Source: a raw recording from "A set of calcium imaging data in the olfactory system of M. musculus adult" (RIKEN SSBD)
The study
In vivo two-photon GCaMP imaging of the adult mouse olfactory system, from sensory neurons in the nose to mitral/tufted cells in the olfactory bulb, comparing activity during nasal airflow and during odors at several dilutions.

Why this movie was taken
It is one trial of a series that includes odor trials and increased-airflow trials. Here the odor is amyl acetate 1:2000 (inferred from the file label), with artificial sniffing at one cycle per 0.6 s (inferred). The tissue is olfactory bulb glomeruli, probably mitral/tufted cell dendrites (inferred); GCaMP variant not recorded. Both panels show the same 437 x 24 µm strip. Top, gray: fluorescence, brighter with more calcium. Bottom: dF/F against the mean of 36-41 s, blurred by 4 µm: black no change, red +30%, yellow +80%, white +150% or more, blue -25%, cyan -50%. There are 263 frames, 0.106 s apart, each the mean of 3 scans, covering 36.0 to 63.8 s of a 70 s recording. Stimulus times are not recorded; onset near 43 s is inferred from sampled trials of the series and the end is unknown. No motion or bleaching correction, so tissue shifts and slow drift may appear as dF/F. Not selected for content; may be uneventful.

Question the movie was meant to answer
Does fluorescence in this strip change around odor delivery, and if so where, when and in which direction?

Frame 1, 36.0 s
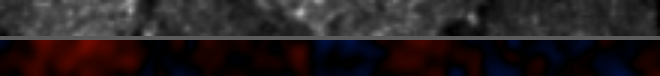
Olfactory bulb glomeruli are where sensory neurons from the nose hand their signal to the brain. In other work, each glomerulus collects axons from neurons expressing one odorant receptor. These axons release glutamate onto the dendritic tufts of mitral and tufted cells, while periglomerular and short-axon interneurons restrain both sides of the synapse. Depolarised tufts admit calcium, which GCaMP reports as brighter fluorescence, so more input or less inhibition should brighten a glomerulus and net inhibition should dim it. Airflow alone can also drive the system, because many sensory neurons respond to mechanical force. The trial asks how amyl acetate changes activity already paced by artificial sniffing.

The strip crosses several patches of granular neuropil, probably tufts of neighbouring glomeruli, separated by dark gaps that may be vessels or unlabelled cell bodies. At 36.0 s, about 7 s before the inferred odor onset, the tissue is near rest but not silent: the patch at one end sits modestly above its own baseline, while part of the central neuropil is slightly below. Because this moment lies inside the reference window, these differences probably reflect sniff-locked or spontaneous activity, though noise or slight tissue movement could contribute. One frame cannot separate these.

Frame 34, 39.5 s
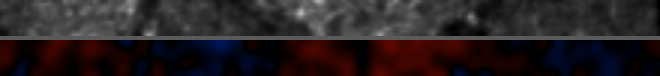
The airflow-sensitive glomeruli already follow the artificial sniff at rest, before any odor response. In the end and central patches calcium swings about 3-5% to either side of baseline once every 0.6 s, and the two rise and fall nearly together. The centre crests at 37.1, 37.7, 38.2, 38.9 and 39.5 s and sags 5-8% below baseline between crests. The second patch, which lies between them, and the neuropil beyond the dark gap show no such rhythm.

Each pulse of air probably excites mechanosensitive sensory neurons of some receptor types but not others. In other work, airflow drives sensory axons in about half of glomeruli, to different degrees (PMC13116878). Traces of odor in the air could also contribute. Tissue moving with the sniff is a weaker explanation, because the patch in between should then swing too. The mean level neither rises nor falls, so any odor response must exceed this rhythm or outlast it.

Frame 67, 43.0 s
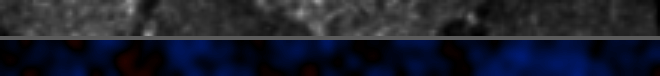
The sniff rhythm continues in the end and central glomeruli, then the whole strip sinks slightly at the close of this interval. The central patch crests 6-7% above baseline at 39.5, 40.0, 40.7 and 41.2 s, one sniff apart, with troughs a few percent below baseline between them. Its crests then shrink to about 4% at 41.8 s and 1% at 42.5 s, and the next trough, at 42.8 s, is the deepest, about 9% below. The neuropil beyond the dark gap still shows no rhythm; it lies about 4% low at 40.7 s and 6% low by 43.0 s.

Shrinking crests could mean a weaker airflow pulse or broader periglomerular and short-axon inhibition. Because patches without a sniff rhythm sink as well, a small optical or axial change is also possible. The tissue pattern stays in register, arguing against sideways movement. The dip falls close to the inferred odor onset, but it is no larger than the resting swings and is not yet an odor response.

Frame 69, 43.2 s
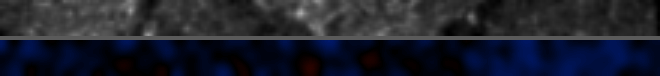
The glomerular tufts show no sustained response over these 0.2 s. The neuropil beyond the dark gap stays about 6% below its baseline throughout, while most other patches sit within about 3% of theirs. A dip that persists here could reflect less sensory drive or more periglomerular inhibition in that glomerulus. Slow axial drift remains possible, and the dip began before any clear odor effect.

The central patch rises by a few percent at 43.1 s and is back near baseline by 43.2 s. That moment is one sniff after its small crest at 42.5 s, so this is probably the next weak sniff-driven crest, though so small a rise could also be scan-to-scan fluctuation. The end patch, which usually crests with it, stays flat. Airflow-driven input therefore looks weak just now, and an odor response should stand out as a rise that outgrows this rhythm across successive frames.

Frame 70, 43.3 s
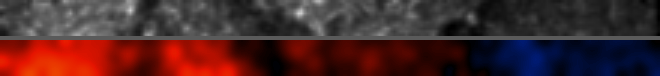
The glomeruli farthest from the dark gap switch on together, probably as a synchronous volley from sensory axons releases glutamate onto their tufts and calcium enters through voltage-gated channels and NMDA receptors. Within about 0.1 s, the end neuropil goes from slightly below baseline to about 30% above it, and the next patch inward, which showed no sniff rhythm at rest, reaches about 25%. The central patch rises only to about 8%, little more than its usual sniff swing. Beyond the dark gap, the neuropil stays below baseline; its dip came first, so it is not evidence of odor-evoked inhibition.

The jump in the first two patches far exceeds the resting rhythm, and the tissue texture brightens in place, arguing against sideways movement. A small axial shift is also a poor explanation for so large and patchy a rise. Unequal gains fit glomeruli with different receptor tuning or local inhibition. The timing matches the inferred amyl acetate onset, but a change in airflow could also recruit mechanosensitive sensory neurons, and one frame cannot show whether the rise persists.

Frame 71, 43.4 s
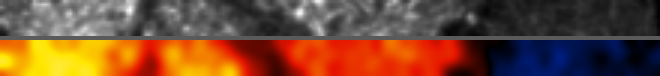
The glomerular response persists and spreads: the central tufts are now clearly recruited, and those that led are still gaining calcium. In 0.1 s the end neuropil climbs from about 30% to 70-75% above baseline, the next patch inward reaches about 55%, and the whole central patch jumps from about 8% to 35-40%. Two successive steps upward, far larger than the resting sniff swing, mark this as a response.

The central patch's later rise could mean weaker or slower sensory input, or stronger presynaptic inhibition, but a smaller response starting at the same moment would also look late. The continued climb probably combines ongoing glutamate release with GCaMP's own lag behind calcium.

The band between the second and central patches rises much less, so the signal follows the neuropil. Beyond the dark gap, the neuropil keeps its earlier shallow dip, so that glomerulus is probably not excited by this stimulus. Odor and airflow remain indistinguishable as the trigger.

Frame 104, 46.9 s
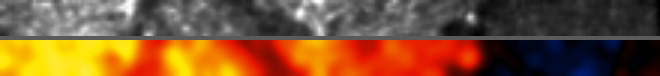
The glomeruli build their response over the first two or three sniffs, then keep pulsing with each sniff as the response slowly shrinks. The first crest, near 43.6 s, reaches about 110% above baseline at the end, 70% in the second patch and 70-75% in the centre. The crests near 44.1-44.8 s are the highest, about 135%, 100-107% and 80-100%. From then on calcium falls and recovers every 0.6 s, by 20-40% of baseline, so sensory input is still arriving in pulses.

Compared crest with crest, each patch has lost only about a quarter by 46.5 s; the lower values at 46.9 s are a sniff trough. Similar fractional losses favor a shared cause, probably sensory neuron adaptation, though presynaptic inhibition could contribute. In other work, habituation of glomerular odor responses was traced mainly to the sensory neurons (PMC4585128).

The second patch crests slightly before the end patch and the centre slightly after, so input or inhibition is timed differently among glomeruli. Beyond the gap, the shallow dip eases from about 6% to 2%, so growing inhibition is not shown.

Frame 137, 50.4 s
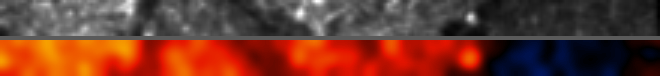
The responding glomeruli keep pulsing with every sniff, so their long plateau is repeated sensory drive rather than slow calcium clearance alone. Crest to crest, from about 47.1 to 50.1 s, the end neuropil declines from 96% to 76% above baseline and the centre from 57-68% to 43-48%. The second patch barely changes, from 71% to 66%. Troughs sink alongside, at the end from about 71% to 47%, which is where 50.4 s falls.

The second patch's slower decline suggests its sensory neurons adapt less, or that local inhibition trims it less, than in its neighbours. A single cause acting equally everywhere therefore looks less likely than at first. Its drops at 47.5 and 48.0 s are ordinary sniff troughs; it crests about 0.05 s before the end patch and 0.1 s before the centre.

The compact bright structure beside the dark gap, perhaps a small cell body or a dendrite in cross-section, pulses later still and also declines. Beyond the gap, the shallow dip stays near 2% and does not pulse, so neither field-wide bleaching nor tissue movement explains the pattern.

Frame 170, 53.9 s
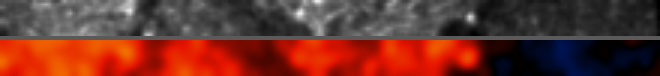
The glomerular tufts are still driven sniff by sniff more than 10 s after onset, and the response goes on shrinking slowly. Crest to crest, from about 50.7 to 53.7 s, the end neuropil eases from 78% to 59% above baseline, the second patch from 63% to 55% and the central patch from 41-50% to 37-41%. Troughs fall too: between sniffs the end returns to about 35% and the central neuropil nearest the dark gap to only 12-13%.

The swings remain large, so much of the drive in each cycle survives. Sensory neuron adaptation, with local differences in presynaptic inhibition, probably explains the slow uneven loss. The sags of the central neuropil at 51.7 and 53.5 s are sniff troughs rather than failures of input, and 53.9 s falls on the way down from a crest. The centre's crests dip to about 28-30% around 52-53 s and recover by 53.8 s, so sniffs are not all equally effective.

Beyond the gap, the neuropil rises a few percent above baseline near 51.1 s and dips again, without pulsing. Neither sustained inhibition nor excitation is shown there.

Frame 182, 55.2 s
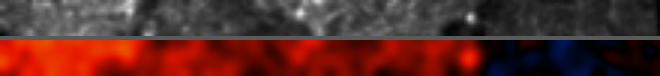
The responding glomeruli complete two more sniff-driven pulses, then fall to the bottom of the cycle. The end and central patches crest together near 54.4 s and again near 54.9-55.0 s, at about 60% then 57% above baseline at the end and 30-38% then 28-32% in the centre. The second patch crests at about 48% near 54.3 and 54.8 s, when the centre is still rising or low. This lead, roughly 0.1 s over the centre, has held throughout the plateau, so its input or its inhibition is probably timed earlier in the sniff.

At 55.2 s the end neuropil is near 32%, about the level of its previous troughs, so sniff phase accounts for most of this fall. The second patch, near 20%, is already a little below its recent troughs of 26-29%. That could be a weaker sniff or the first loss of drive.

The neuropil beyond the gap does not swing, which makes rhythmic tissue movement a poor explanation. The rhythm shows pulsed drive but cannot by itself separate odor from mechanical input.

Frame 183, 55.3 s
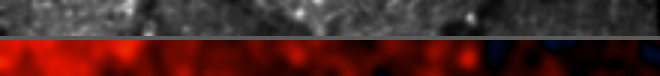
The responding glomeruli keep losing calcium together and now fall below the level between earlier sniffs, which suggests their drive is ending, though one weak sniff could look the same. In 0.1 s the end neuropil slips from about 32% to 23% above baseline, where its previous troughs stopped near 32-36%. The second patch falls from about 20% to 13%, although by its own rhythm it should be turning upward. Much of the central neuropil sinks to about 10%. The compact bright structure beside the dark gap still stands out near 25%, consistent with its habit of lagging the tufts around it.

Beyond the gap, the neuropil moves the other way, from a shallow dip to slightly above baseline, which argues against field-wide dimming. The shift is within its usual fluctuation, so release from inhibition is not shown.

If airflow still paces effective input, the second patch should rebound by about 55.5 s and the end and central patches near 55.6 s; failure to do so would favor stimulus offset.

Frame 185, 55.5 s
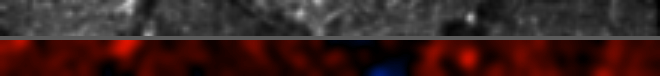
The responding glomeruli are losing their drive: calcium falls through the point where the second patch should have rebounded, which favors stimulus offset over a sniff trough. The end neuropil drops from about 23% above baseline to 16% at 55.4 s and 9% at 55.5 s, far below any trough of the plateau, except for a bright spot at its inner edge that stays near 25%. The second patch never recovers and slips to about 5%, while much of the central neuropil reaches baseline and one corner dips below it. The end and central patches are not due to crest until about 55.6 s, so one weak or late sniff is still possible.

This fast fall shows that the indicator can clear quickly, so the long plateau needed repeated sensory input. Beyond the dark gap, the neuropil rises to about 8% above baseline. That could be release from inhibition as its neighbours quieten, but a small axial shift could also produce opposite changes. The compact structure beside the gap still holds near 20-25%.

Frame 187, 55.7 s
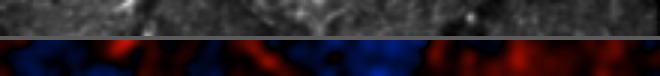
The responding glomeruli have lost their drive and return to their resting level. The crest due near 55.6 s in the end and central patches does not come. Instead, calcium in the end neuropil falls from about 9% above baseline to baseline by 55.7 s, with parts about 5% below. The second patch is at baseline, and the central neuropil slips to about 4-5% below. A missed crest in both patches strengthens the case for stimulus offset. A dip this shallow is still within the resting sniff swing, so it is not yet an undershoot.

Beyond the gap, the neuropil stays about 7% above baseline, so uniform bleaching is a poor explanation for the fall. The fine pattern of the end patch has changed by the time its mean brightness is back at rest: the spot at its inner edge stays near 25%, and an oblique process between the second and central patches near 20%. That fits a small local displacement, or calcium lingering in particular processes. The compact structure fades to about 10%, later than the tufts around it.

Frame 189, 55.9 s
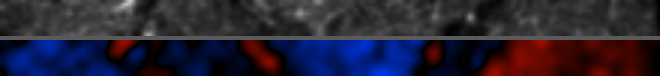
The responding glomeruli sink below rest, so this is no longer just calcium clearing after a response: simple decay would stop at baseline. In 0.2 s the end neuropil goes from baseline to about 8-10% below, and the central neuropil becomes almost uniformly low, mostly 10-12% and up to about 16% below. The second patch dips only about 3%. Outlasting periglomerular or short-axon inhibition, tuft after-hyperpolarisation, or loss of airflow-driven resting activity could each do this. Depth does not follow the size of the response: the second patch responded at least as strongly as the centre but dips least. It was also the patch without a sniff rhythm at rest, which favors loss of that resting drive.

Beyond the dark gap, the neuropil stays about 9% above baseline and becomes more even. Disinhibition remains possible, as does a small axial shift. The bright spot at the end patch's inner edge has a low spot beside it, as slight displacement of a bright edge would produce, so its persistence need not be retained calcium. The compact structure is now near baseline.

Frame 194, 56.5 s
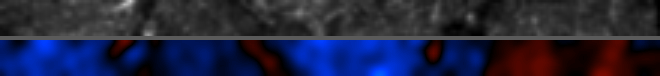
The responding glomeruli settle into a sustained undershoot, with no return of the large sniff-driven pulses. Over one full sniff cycle, the end neuropil deepens from about 8% to 12-14% below rest, the second patch becomes more evenly low at about 7%, and the centre reaches 13-17%. The end sinks smoothly, with no crest. The central neuropil nearer the dark gap pauses near 8% below at about 56.2 s before sinking again; that is when a sniff crest was due, so a faint rhythm may survive there. The effective drive has ended, although artificial sniffing probably continues. Lingering inhibition, tuft after-hyperpolarisation or loss of resting sensory drive remain possible causes.

Beyond the dark gap, the neuropil peaks near 11% above baseline at 56.1 s, then eases to about 6% while its neighbours stay low. If it was disinhibited, that release is not following their recovery.

The oblique process fades to about 10% above baseline as the tufts around it darken, but stays brighter than them. A slightly displaced bright edge could look the same, and such displacement could contribute to the undershoot.

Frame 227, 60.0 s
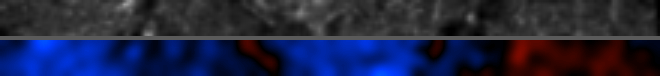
The glomeruli that responded stay below rest for a further 3.5 s, while sniffing still leaves a faint rhythm in the centre. The end neuropil levels off at about 16% below baseline by 57.0 s, the centre averages 11-15% below and the second patch about 7%. The centre still swings about 2% to either side every 0.6 s, in step with the earlier pulses but at half its resting size. The end patch's rhythm has almost gone, under 1% compared with over 3% at rest.

So the sniffs go on but drive these tufts less than before the stimulus. That supports reduced resting sensory drive, probably from adaptation; in other work, blocking a nostril lowers resting glomerular calcium (PMC13116878). Prolonged periglomerular inhibition would also shrink the rhythm, while 4 s is long for after-hyperpolarisation. The level forms quickly and then stays flat, so bleaching is a poor explanation, but a lasting local displacement, as the still-raised oblique process hints, could contribute.

Beyond the dark gap, the neuropil fluctuates between baseline and about 10% above without tracking its neighbours, which gives little support to disinhibition by them.

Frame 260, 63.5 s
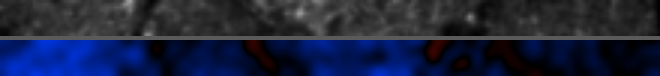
The glomeruli that responded remain below rest about 8 s after their drive collapsed, while the glomerulus beyond the dark gap loses its late rise. The end neuropil holds flat near 16% below baseline and the second patch near 6%. The central patch still rises and falls with each sniff, between about 6-9% and 12-17% below. Its shallower dip at 63.5 s is one of these crests, not recovery.

Beyond the gap, the neuropil falls to around baseline at 60.6 s, partly rebounds to about 4% at 61.1 s, then stays within a few percent of baseline from 61.7 s. Its rise ends without its neighbours recovering, which further weakens disinhibition by them. One shared axial shift is also a poorer explanation for both effects, because it should relax in both places.

Such a long, flat undershoot with a weakened sniff rhythm probably reflects reduced resting sensory drive after adaptation, or prolonged periglomerular inhibition. A lasting local displacement, as the still-raised oblique process hints, could contribute. No excitation on the scale of the stimulus response returns.

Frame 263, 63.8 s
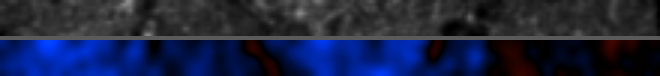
The responding glomeruli end the movie still below rest, so the undershoot has now outlasted the collapse of their drive by about 8 s without clear recovery. The end neuropil holds near 16% below baseline and the second patch near 6-7%. The centre goes from about 8-9% to 12-15% below within 0.3 s, as expected from a sniff crest to the following trough, so sniffs still reach it weakly. Reduced resting sensory drive or prolonged inhibition remains plausible, and local displacement could contribute.

Beyond the dark gap, one part of the neuropil rises slightly while the average stays within about 2% of baseline. So small a change is fluctuation.

Overall, this strip shows a resting sniff rhythm in the end and central patches, patchy excitation from about 43.3 s, a slowly declining plateau pulsed at every sniff, and a collapse to baseline between about 55.1 and 55.7 s. Strong excitation of the second patch, which ignored airflow at rest, favors amyl acetate as the trigger, but this trial alone cannot exclude an airflow change.

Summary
Olfactory bulb glomeruli receive glutamate from sensory axons onto, probably, mitral/tufted cell tufts. GCaMP reports the resulting calcium, while local interneurons limit it. Before the stimulus, the end and central patches already swung about 3-5% to either side of baseline at every 0.6 s sniff; the second patch and the neuropil beyond the dark gap did not. At 43.3 s the end patch rose to about 30% above baseline and the second patch to about 25%; the centre was clearly recruited at 43.4 s. The response built over two or three sniffs to crests of roughly 135%, 100-107% and 80-100% at 44.1-44.8 s. It then declined slowly, pulsing at every sniff, to crests of about 57%, 48% and 30% by 55 s. Input was therefore repeated but weakening, probably through sensory neuron adaptation. From about 55.1 s the signal collapsed, reaching baseline by 55.7 s and then an undershoot that lasted to 63.8 s. The neuropil beyond the gap was never excited: it was slightly low during the plateau, rose to about 10% after the collapse and was back near baseline from 61.7 s.

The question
Largely answered. Three patches, from the end neuropil to the centre, brighten at 43.3-43.4 s, peak at 44.1-44.8 s and stay raised until about 55.5 s. Size, persistence and patchiness make movement a poor explanation. From about 57 s the same patches lie about 16% (end), 7% (second) and 11-15% (centre) below baseline. This level forms quickly and then stays flat, unlike bleaching, but the fine tissue pattern changes at the same time, so a small displacement may contribute. Beyond the gap, the dip of about 6% begins before onset, so it is not evidence of odor inhibition. Stimulus times are unrecorded. In the companion trial with increased airflow, the second patch reaches only about 15% while the neuropil beyond the gap reaches about 35%, the reverse of this trial. That argues for amyl acetate rather than an airflow increase, from one trial of each kind.

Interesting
1. The undershoot is deepest in the patches that had a sniff rhythm at rest and shallow in the second patch, which had none despite a strong response. Afterwards the rhythm is halved in the centre and nearly gone at the end. The stimulus may leave airflow-driven resting input depressed; prolonged inhibition or displacement could also contribute. The airflow trial shows a similar undershoot in the same two patches, so it is not specific to odor. I am confident of the dimming and moderately so of reduced resting drive. Test it with longer recordings, blank trials, a calcium-insensitive marker and sniffing paused before and after odor.

2. Throughout the plateau the second patch crests about 0.05-0.07 s before the end patch, and the centre about 0.06-0.07 s after it. At rest the end and centre were within about 0.03 s of each other, so the stimulus separates them in time. Confidence in the lags is fairly high, over about 16 cycles; their cause, sensory timing or inhibition, is open. Test it against recorded airflow, at higher frame rate and several sniff frequencies and odor strengths.

3. Beyond the gap, calcium rose as its neighbours collapsed. Disinhibition could link them, but later fluctuations did not track the neighbours and a small axial shift could cause opposite changes. Confidence is low. Test it with repeated trials, volumetric imaging and silencing of short-axon cells.

